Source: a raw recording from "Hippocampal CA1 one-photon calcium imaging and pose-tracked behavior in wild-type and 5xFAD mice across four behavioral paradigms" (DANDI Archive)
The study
A collection of 201 sessions from 47 mice in three open-field tasks and a contextual fear task, some with saline or MK-801. It was made for asking how CA1 cells represent place, movement, objects and context across days, genotypes and treatments.

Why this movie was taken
It is one of many sessions, not chosen for what it shows. A wild-type male (H32, 8 months) is in a 44 x 44 cm arena with four fixed objects, day 4 of 4; no drug is mentioned. GCaMP6s brightens as calcium rises in active neurons; a head-mounted miniscope films dorsal CA1 through a GRIN lens. Left: fluorescence. Right: local dF/F above each pixel's 30th percentile in this clip, diffuse background removed, black 0 to white +43.7%; field-wide changes show only on the left. The 59.52 s clip starts 154 s into the session: 169 frames, each averaging 7 raw frames (about 0.35 s), so faster changes are blurred. Pixels 2.53 µm; lossy compression leaves blocky texture; rigid motion correction (largest shift 0.5 px); no bleaching correction. Scored behaviour: in a corner throughout, speed 0 to 1 cm/s, many motionless bouts of about 1 to 4 s. The animal is not shown.

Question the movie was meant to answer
Which spots in the CA1 field change in brightness, when and where, and does this relate to the scored behaviour?

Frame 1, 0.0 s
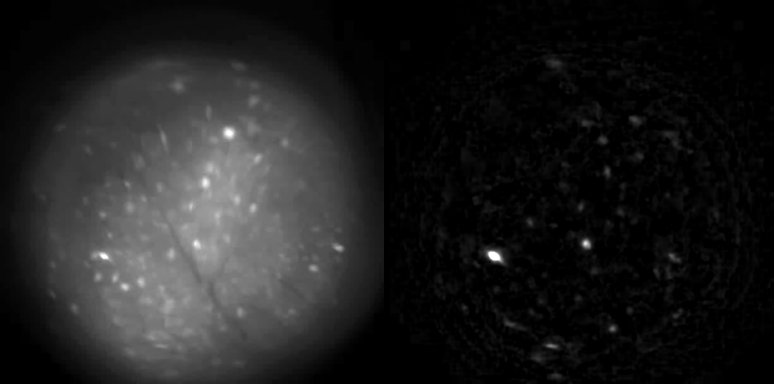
Dorsal CA1 of an awake mouse is being viewed through a GRIN lens, with pyramidal cells, probably the main labelled population, seen as small spots on a haze of out-of-focus neuropil and deeper cells. Blood absorbs the light, so vessels cross the field as dark branching lines. When a CA1 neuron fires, especially in a burst, calcium enters through voltage-gated channels and GCaMP6s brightens; its signal decays over a second or more, outlasting the spikes. In other work, CA1 cells fire sparsely: place cells during movement, and brief groups of cells during sharp-wave ripples at rest. Here the mouse stays almost still in a corner, so the clip probes activity during quiet pauses rather than running through place fields.

At this moment only a few neurons are well above their own baseline. One near the edge of the field saturates the dF/F scale, so its calcium is at least 44% up; a second, beside the main vessel, is moderately raised, and a few others are faint. The brightest cell in raw fluorescence, on the far side of the field, is nearly absent from dF/F, so its brightness reflects a steady level, perhaps strong expression or sustained calcium, rather than a transient. Whether the active cells are rising or decaying cannot yet be told.

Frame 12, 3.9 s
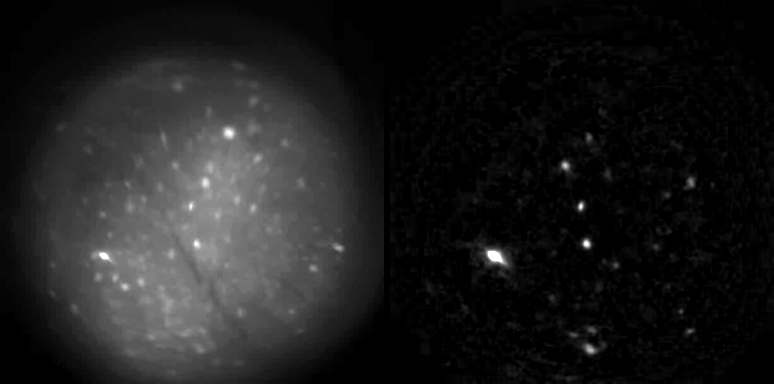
CA1 neurons fire at staggered times as the mouse settles in its corner. The haze from neuropil and deeper cells brightens by about 7% in the first second, then dims by 13% after scored stillness begins at 1.2 s, so the field's summed calcium probably falls as movement stops, though blood volume could contribute. A cell just beyond the upper end of the main vessel nears saturation within 0.7 s, holds until about 2 s, then declines. That is the expected shape of a burst: calcium enters fast, then is pumped out as GCaMP6s slowly releases it.

The cell beside the vessel dips, jumps at 1.4 s, peaks at 2 to 3 s and declines, so it was re-excited. Three cells near the lower rim rise in the same frame, so shared input is plausible as the mouse comes to rest, perhaps a ripple, but none was recorded. Another cell farther along joins by about 2 s, and a lower-rim neuron switches on at 3.9 s. The rim cell dims over the first two seconds and brightens again from 3.2 s with an expanding glow, which favours renewed firing over simple decay.

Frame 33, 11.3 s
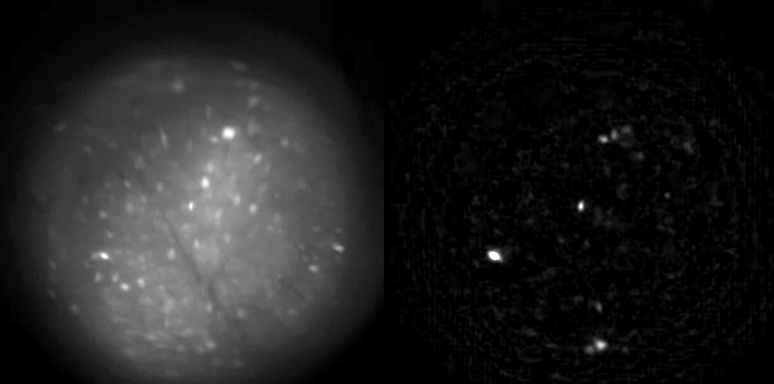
The active set of CA1 neurons turns over as the mouse makes a short movement (5.7 to 6.7 s) and then stays motionless until 10.8 s. The cell beside the main vessel declines smoothly to about a third of its peak brightness by 11.3 s, halving in about five seconds. That is slow for GCaMP6s after a few spikes, so tapering spiking, a large calcium load or strong buffering by the indicator probably prolongs it. The cell beyond the vessel's upper end dims to 5.7 s, then fires again as the mouse moves, jumping by 6.4 s and levelling off near 7 s.

Between 6.7 and 7.4 s, two adjacent neurons beside the steadily bright cell switch on and several scattered cells rise weakly. The movement has just ended, so this near-coincidence could reflect input tied to the movement or a ripple early in the pause. Most weak cells then fade and the raw haze sinks by about 10% over the long pause, as expected if overall activity drops. By 9.9 s a neuron near the lower rim becomes active even so, next to one that had been fading. The rim cell loses its glow and its raw fluorescence starts to fall, though it still clips the dF/F scale.

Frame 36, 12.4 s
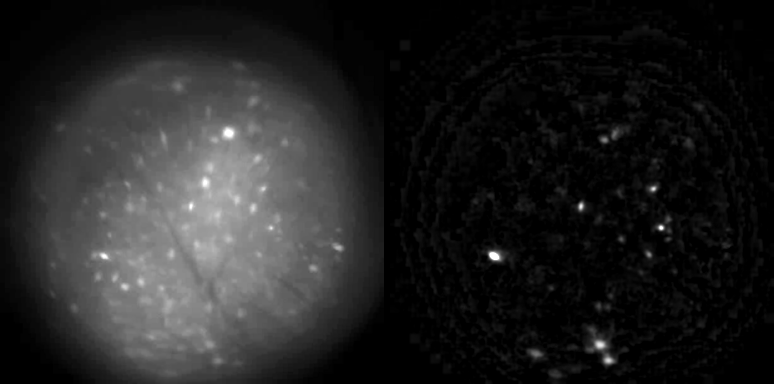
CA1 activity surges as the mouse ends four seconds of stillness at 10.8 s. The raw haze of neuropil and deeper cells, at its lowest so far, begins rising within a frame and is about 22% brighter by 12.4 s, then levels off as the mouse becomes motionless again at 12.2 s. Vessel contrast and image position stay steady, so focus or image shift is an unlikely main cause; more input and firing across CA1 is likelier.

Single neurons follow the haze by about half a second. The first, opposite the saturated rim cell, stands out by 11.7 s with a weaker neighbour; it was probably nearly silent beforehand, because calcium-free GCaMP6s is dim. By 12.0 s a cell adjoining the active lower-rim neuron joins, and by 12.4 s another switches on near the first. In head-fixed mice, small movements during immobility raise theta, cut the ripple rate by about 70% and engage a subset of place cells [PMC13400744], so arousal-linked drive fits these onsets better than a ripple. Meanwhile the group beside the steadily bright cell fades, and the rim cell, though still clipped, keeps losing raw brightness.

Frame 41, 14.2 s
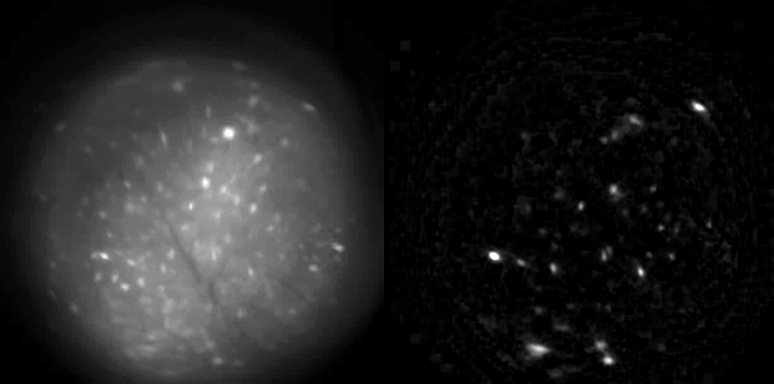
Activity in CA1 passes to another set of neurons while the mouse is scored motionless (12.2 to 14.3 s). The cells recruited opposite the rim cell around 11.7 to 12.4 s mostly dim over about 1.5 s, as expected when firing stops and GCaMP6s slowly releases calcium. A weak cell beside the saturated rim cell appears by 12.8 s, peaks near 13.1 s and fades only slightly. By 13.5 s three more neurons, spread across the middle of the field, switch on within one frame of each other. They then diverge: one soon dims, while the one farthest from the rim cell is still rising at 14.2 s. Shared input is possible, with different amounts of later firing.

Two rim neurons climb more gradually. One near the steadily bright cell starts by 12.8 s and is almost saturated by 14.2 s; another, on the lower rim, strengthens from 13.5 s. Rises over several frames probably reflect repeated spikes adding calcium, rather than one brief burst. These onsets fall within a pause, when ripples are commonest, so a ripple contribution is plausible here but unmeasured. The raw haze has stopped rising and dims slightly.

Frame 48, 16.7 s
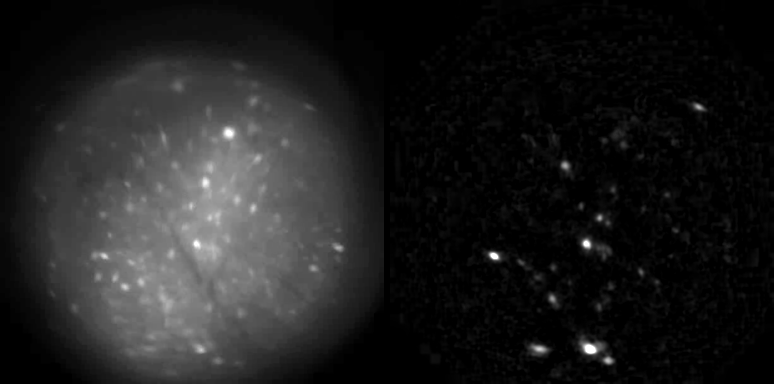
CA1 activity shifts again, from many weakly active neurons to a few strongly active ones, as the mouse moves slightly between two pauses (14.3 to 15.9 s). The raw haze rises about 5% from 14.9 s and falls again as stillness returns. The mid-field cells that came on near 13.5 s fade from about 14.9 s, and the rim neuron near the steadily bright cell falls over two seconds, consistent with firing that has stopped or slowed.

A close pair in mid-field appears by 15.6 s. By 15.9 s the neuron beside the main vessel, active at the start of the clip, jumps from near baseline to near saturation and holds there to 16.7 s, suggesting a strong burst with some continued firing. A curved glow next to it rises at the same time; it could be dendrite, neighbouring cells or scattered light. A lower-rim neuron climbs from 15.6 s to saturation by 16.3 s, as another between it and the saturated rim cell peaks near 15.9 s.

These clustered onsets fall at the end of the movement and the start of the pause, so they could follow either movement-linked drive or a ripple. One more mid-field neuron joins only at 16.7 s, so recruitment is again staggered.

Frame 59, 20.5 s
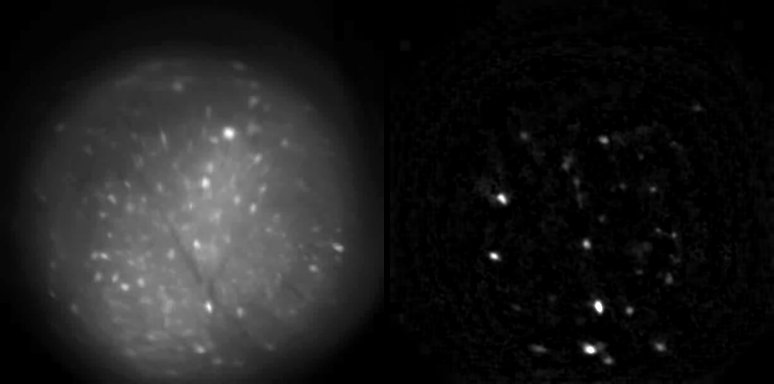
Strong firing in CA1 moves to two new neurons about three seconds apart. A cell at the lower end of the main vessel goes from near baseline to saturation by 17.4 s, while the mouse is motionless. Its raw fluorescence peaks at 18.1 s and then declines steadily, although the clipped dF/F still looks saturated at 20.5 s. By 20.5 s a second neuron, farther up the same side as the long-bright rim cell, is strongly active after being near baseline at 19.8 s. One shared volley cannot explain both.

Between these, the mouse moves briefly (17.9 to 19.0 s) and the raw haze brightens by about 4%. The neuron beside the main vessel, which had been fading since 16.7 s, clearly brightens again at 19.1 to 19.5 s, and a neuron next to the steadily bright cell re-fires at about the same time. Weak cells opposite the rim cell appear from 19.1 s, and another joins on the lower rim by 19.8 s. These onsets lag the movement by up to a second, so drive linked to it is plausible, but several occur once the mouse is still again and a ripple cannot be excluded.

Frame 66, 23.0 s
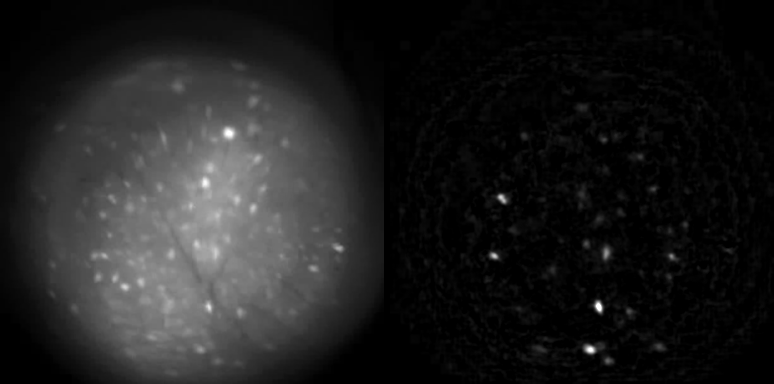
CA1 enters a lull while the mouse is motionless (20.7 to 22.5 s), and a new wave begins as soon as it moves again. During the pause the raw haze lies flat near its lowest level and most neurons active at 20.5 s fade without re-firing: the cell beside the main vessel loses ground steadily, the weak cells opposite the rim cell largely disappear, and the recently recruited upper neuron dims slowly. The rim cell now drops out of saturation, though its raw fluorescence has been falling since about 9 s. The neuron at the vessel's lower end and the brightest lower-rim cell still look near saturation, but both decay smoothly in raw fluorescence, so old bursts with slow calcium clearance explain them without new firing.

One neuron on the far side reappears at 22.7 s, and at 23.0 s a neuron where the vessels converge rises within one frame, with faint patches across mid-field. The haze starts to brighten at 22.7 s, one frame after stillness ends, and gains about 10% by 23.0 s. Input arriving with the movement could excite cells and neuropil together; a blood-volume change could also contribute.

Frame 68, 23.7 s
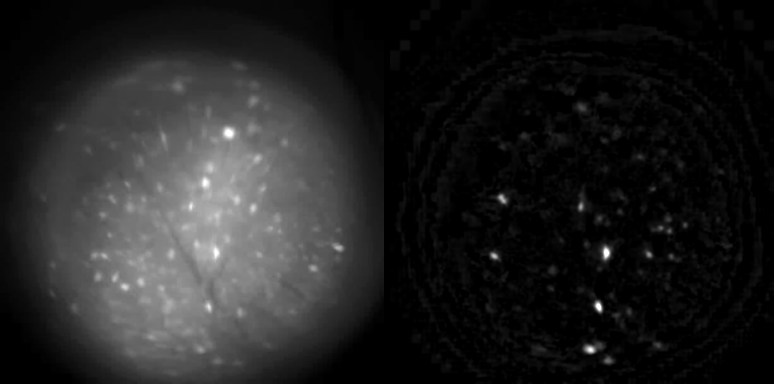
The wave that began as the mouse left stillness at 22.5 s becomes focused firing in a few CA1 neurons, while the haze climbs on to about 19% above its level in the pause. The neuron just above the vessel junction climbs from moderate to saturation by 23.4 s and holds to 23.7 s, with a clear rise in raw fluorescence. This two-step rise suggests a burst that continued past the first frame, with slow GCaMP6s binding adding to the delay. A mid-field neuron farther up, the one beyond the main vessel's upper end, switches on again by 23.4 s and persists, and by 23.7 s a loose group of weak cells appears to one side, so recruitment is spread over about 0.7 s.

The far-side neuron seen at 22.7 s has nearly vanished, probably after only a few spikes, while a neighbour has come on. The upper neuron keeps dimming. Persistence in single cells favours real firing over a focus shift for them; the weak patches are less certain. Because the mouse is moving slightly rather than motionless, drive linked to movement or arousal is likelier than a ripple, although neither was recorded electrically.

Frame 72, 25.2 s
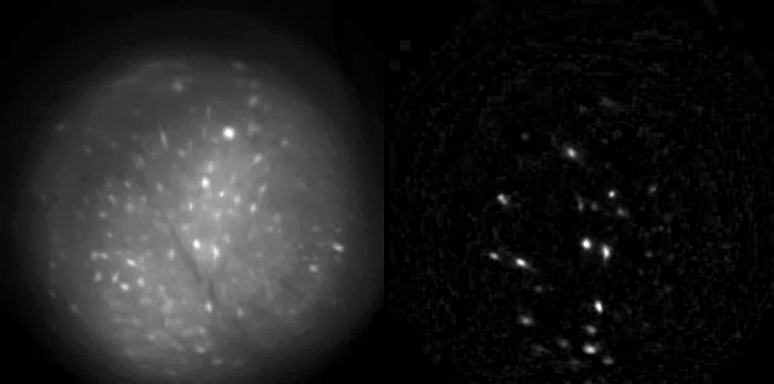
CA1 recruits neurons in three quick steps rather than letting the 23.0 s wave die out, while the mouse is still making small movements in its corner. A mid-field neuron above the vessel-junction cell comes on at 24.1 s and strengthens by 24.4 s. By then three more have joined: a close neighbour, a cell higher in the field and one just above the bright lower-rim cell. Three others are faint at 24.8 s. By 25.2 s two of these are strongly active, and both have fired before: the cell beside the main vessel, next to the junction cell, and the cell immediately beside the long-bright rim cell, which had come on near 12.8 s. Their near-simultaneous rise suggests shared input, with firing probably starting late in the 24.8 s average. The second cell's tapering extension could be dendrite or scattered light.

The loose group of weak cells fades, and the junction cell declines slowly, so its firing has probably slowed. The raw haze dims as these neurons brighten, so a field-wide brightening cannot explain their onset. The mouse was not motionless, which makes a ripple less likely than movement-linked input.

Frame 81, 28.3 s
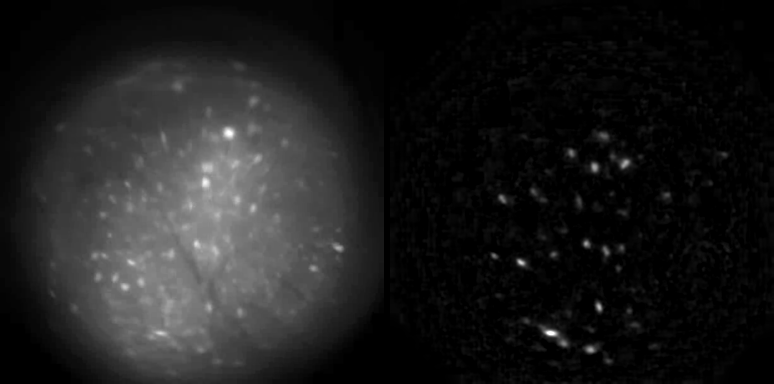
CA1 adds neurons in two phases, one as the mouse comes to rest and one during the pause that follows (motionless from 26.4 s). Between 26.2 and 26.9 s, as a second rise of the raw haze peaks and turns down, faint neurons join around the cell beside the main vessel and the junction cell, and farther out in mid-field. Most reach only low dF/F and weaken by 28.3 s, as expected after a few spikes. By 27.6 s two neurons below the steadily bright cell switch on within one frame and stay raised to 28.3 s. Shared input is plausible, and since the mouse is motionless a ripple is possible, though unmeasured.

On the lower rim, an elongated neuron is faint at 26.9 s, climbs through 27.3 s and nears saturation by 27.6 s, probably through repeated spikes adding calcium. Its trailing glow may be dendrite or an adjacent cell.

The cell beside the vessel loses about a third of its raw fluorescence between 25.5 and 28.3 s, and the cell beside the rim cell less; the junction and bright lower-rim cells also decline. Their smooth, slow falls fit reduced firing plus slow calcium clearance and GCaMP6s release.

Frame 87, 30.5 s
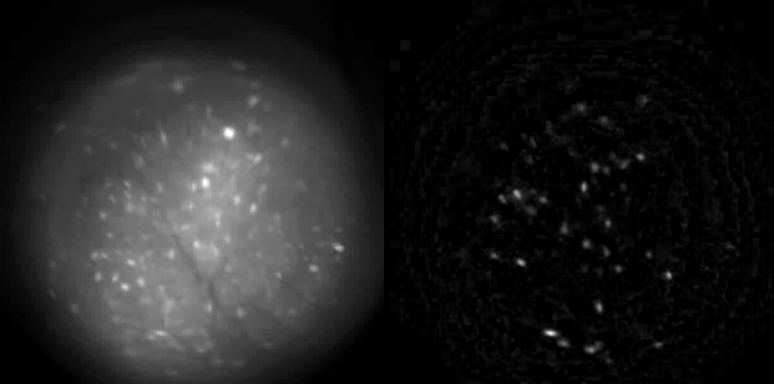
CA1 moves from a few strongly active neurons to many weak ones as the mouse leaves stillness at 28.9 s. While it is still motionless, a mid-field neuron below the steadily bright cell comes on at 28.7 s, peaks near 29.1 s and fades, consistent with a short burst. The raw haze then starts rising at 29.4 s and gains about 9% by 30.5 s. A neuron across the vessel junction appears with it and stays raised, probably with some continued spiking.

At 30.1 s, about a second into the movement, a loose cluster beyond the main vessel's upper end rises and spreads by 30.5 s, along with scattered faint cells. Shared input that arrives with the movement is plausible and fits better than a ripple, which is commonest in stillness. Faint patches brighten together with the haze, so neuropil or out-of-focus cells may supply the weakest signals.

The earlier pair below the steadily bright cell declines as calcium clears. On the lower rim, the elongated neuron's glow shrinks, leaving a distinct second spot that favours an adjacent cell over dendrite.

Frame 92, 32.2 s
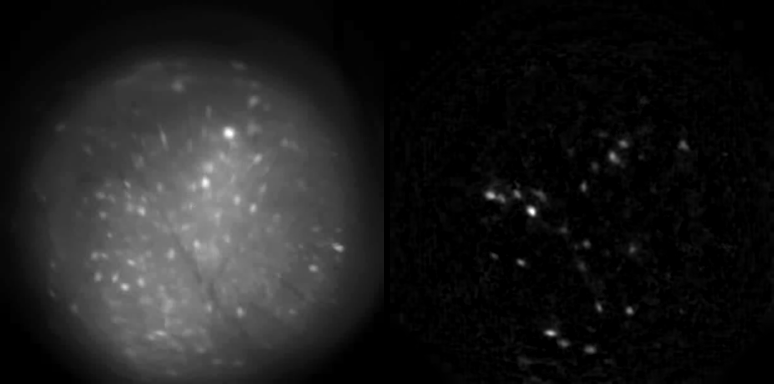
CA1 activity condenses again, from many weak neurons to one strong burst and a few local followers, as the mouse comes to rest at 30.8 s. In that frame a neuron beside the cluster near the main vessel's upper end jumps from near baseline to saturation, as expected of a burst. A thin curved line lights up with it and reaches a spot that was already faintly active, so it is probably a dendrite passing that cell. The line has dimmed by 32.2 s, when the soma, though still bright, has lost about a quarter of its raw brightness; thin dendrites clear calcium faster than somata.

A cell below the steadily bright one also rises at 30.8 s, and its neighbour strengthens around 31.9 s. Another neuron, near the vessel's lower end, joins by 31.5 s. The cluster's outer cells brighten only from 31.9 s, which suggests staggered recruitment. These onsets mark the start of a pause, so a ripple is possible but was not recorded. Most scattered weak signals fade as the haze dims in stillness, so some probably reflected neuropil rather than spiking in the marked cells.

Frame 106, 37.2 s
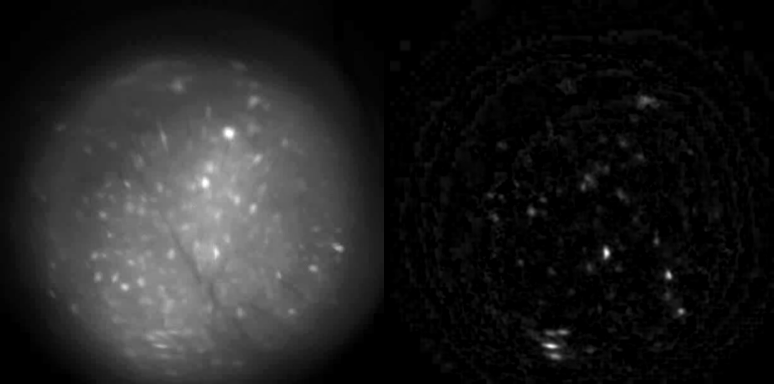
CA1 goes quiet over about three seconds, then a few neurons fire strongly. The burst cell near the main vessel's upper end stays bright at 32.9 s, is clearly lower by 34.0 s and is weak by 35.4 s. Its clustered neighbours fade with it, as expected once spiking slows and calcium is pumped out. The haze rises briefly when the mouse moves at 32.4 s and sinks again in the next pause (33.1 to 34.4 s).

The lull is incomplete: by 34.0 s a lower-rim neuron joins its already active neighbour, and by 34.7 s a cell beside the steadily bright one comes on and then fades. The mouse is no longer scored motionless after 34.4 s, yet the haze stays low for two more seconds, so leaving stillness does not always raise it.

By 36.5 s the neuron just above the vessel junction, the one that fired near 23 s, jumps from near baseline to saturation, while a mid-field cell gains an active neighbour. By 37.2 s two neurons beyond the junction cell and others on the lower rim have switched on, and the haze has gained about 14%. Shared input during this movement is plausible, with staggered onsets; the faintest patches may be neuropil, but the compact cells more likely reflect firing.

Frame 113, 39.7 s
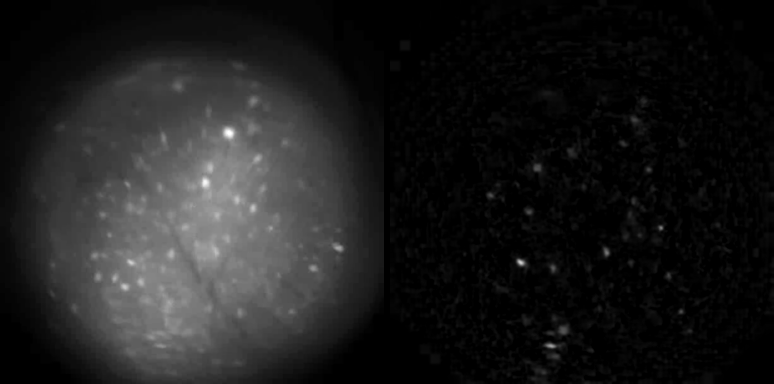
The wave of CA1 activity from about 36.5 s winds down as the mouse stops moving at 37.7 s, but two more neurons fire strongly as it fades. One, beyond the junction cell and above the two recruited by 37.2 s, is weak at 37.6 s, saturates by 37.9 s and is faint again by 39.7 s. Its climb over two frames suggests a short run of spikes followed by calcium clearance.

The second, across the main vessel from the junction cell, is the cell beside the rim cell that fired near 25 s. It is near its clip baseline at 38.3 s but saturated by 39.0 s, and still bright at 39.7 s. It fires about a second into the pause, as earlier cells decay and the raw haze dims, so neither a field-wide brightening nor the earlier wave's onset explains it; separate or delayed input is likelier, and a ripple is possible.

The junction cell falls smoothly in raw fluorescence from about 37 s, and the lower-rim group shrinks, consistent with slowed firing. A few scattered neurons stay weakly active, so the network is quieter but not silent.

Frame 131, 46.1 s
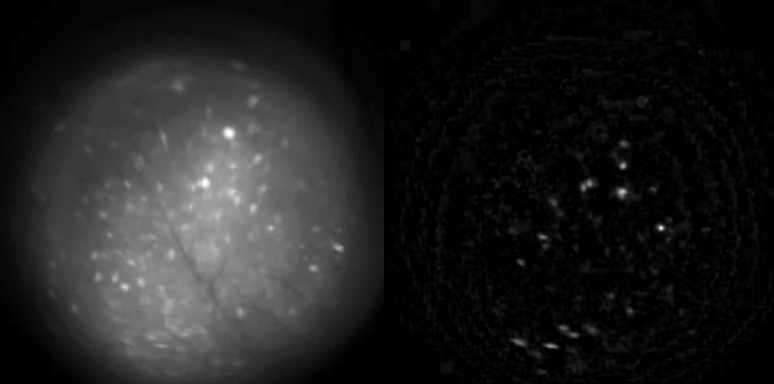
CA1 activity moves from the lower rim into mid-field, with a clear common onset after the mouse leaves stillness. During the pause, one lower-rim neuron is saturated by 40.7 s and a fainter one is active nearer the old rim cell. The mouse stirs at 41.1 s and the raw haze rises from 41.5 s. A neighbouring lower-rim cell, active earlier, re-fires by 41.8 s, and another joins from 42.2 s.

At 42.2 to 42.5 s about eleven neurons switch on within two frames. A mid-field neuron at or beside the second-brightest raw spot saturates, and three cells on the far side, opposite the old rim cell, come on with it. Such a tight, scattered onset points to shared input, about a second into the movement, rather than a chain from cell to cell. Their responses diverge: the far-side cells fade within about two seconds, while the mid-field cell declines more slowly. In the next pause (43.1 to 45.1 s) a cell adjacent to it and others beside the vessel's upper end strengthen.

By 46.1 s, as the mouse moves again, neurons below the steadily bright cell are active and the far-side cell that fired near 38 s fires strongly. The cell across from the junction decays over about six seconds.

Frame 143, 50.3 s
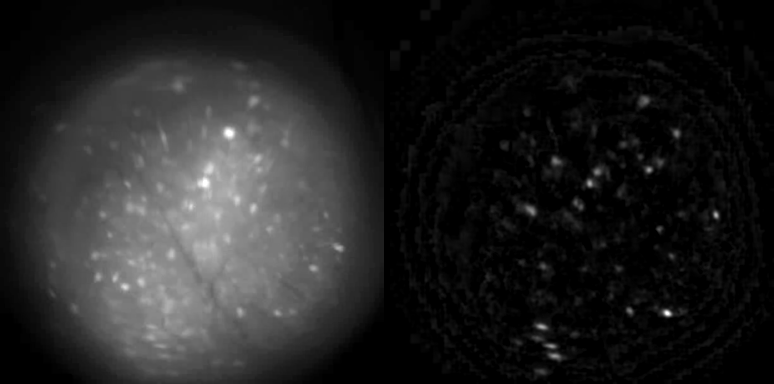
CA1 activity rises, falls and rises again as the mouse moves (45.1 to 47.7 s), pauses (to 48.9 s) and moves once more. In the first movement the raw haze gains about 17%. By 46.8 s the far-side neuron is saturated and the elongated mid-field cell beyond the vessel's upper end switches on. The uppermost of the cells below the steadily bright one peaks near 47.5 s, as a neuron farther out on that side appears and strengthens by 48.2 s. The far-side neuron fades steadily from 46.4 s, but an adjacent neuron about 8 µm away comes on at 47.5 s and keeps the spot bright until about 49 s; this is a handover between neighbours, not one long burst.

In the pause most of these cells and the haze weaken, although a neuron at the vessel's lower end brightens by 48.2 s. When stillness ends at 48.9 s the haze rises again at once. At 49.6 s two mid-field neighbours and new lower-rim cells rise, and by 50.3 s a cell beyond the vessel-end neuron is strongly active, with others near the vessel's upper end and across mid-field. Shared input linked to movement is likelier here than a ripple; neuropil may explain the faintest patches, but hardly the strong compact cells.

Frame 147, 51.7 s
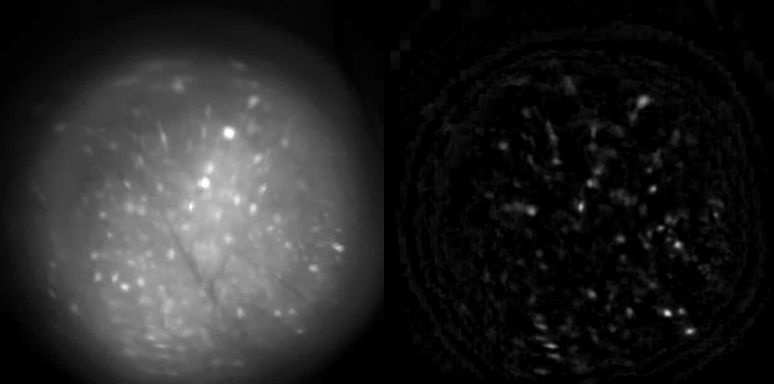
CA1 passes activity from the 50.3 s group to a new set of neurons in small steps, during the clip's longest spell without stillness since 37.7 s. The raw haze keeps climbing, from 98 to 107 units, the highest so far, so input and firing across the field are probably still building. By 51.0 s two small neurons on the far side of the vessel junction come on; more join beside them by 51.4 s, and one is clearly brighter by 51.7 s. Also at 51.4 s, a neuron farther toward the rim from the strongly active cell beyond the vessel end switches on, and the mid-field cell near the main vessel's upper end, weak at 50.3 s, strengthens visibly in raw fluorescence. Such clustered but staggered onsets fit a shared drive with different spike times or numbers. The mouse has been moving slightly since 48.9 s, so a ripple is not the first explanation.

Meanwhile the lower-rim group and several scattered cells lose brightness within about a second, probably because they fired only briefly, whereas the cell beyond the vessel end dims more slowly. A thin streak high in the field brightens gradually with the haze; it could be a neurite or an elongated cell. Some of the faintest patches may be neuropil.

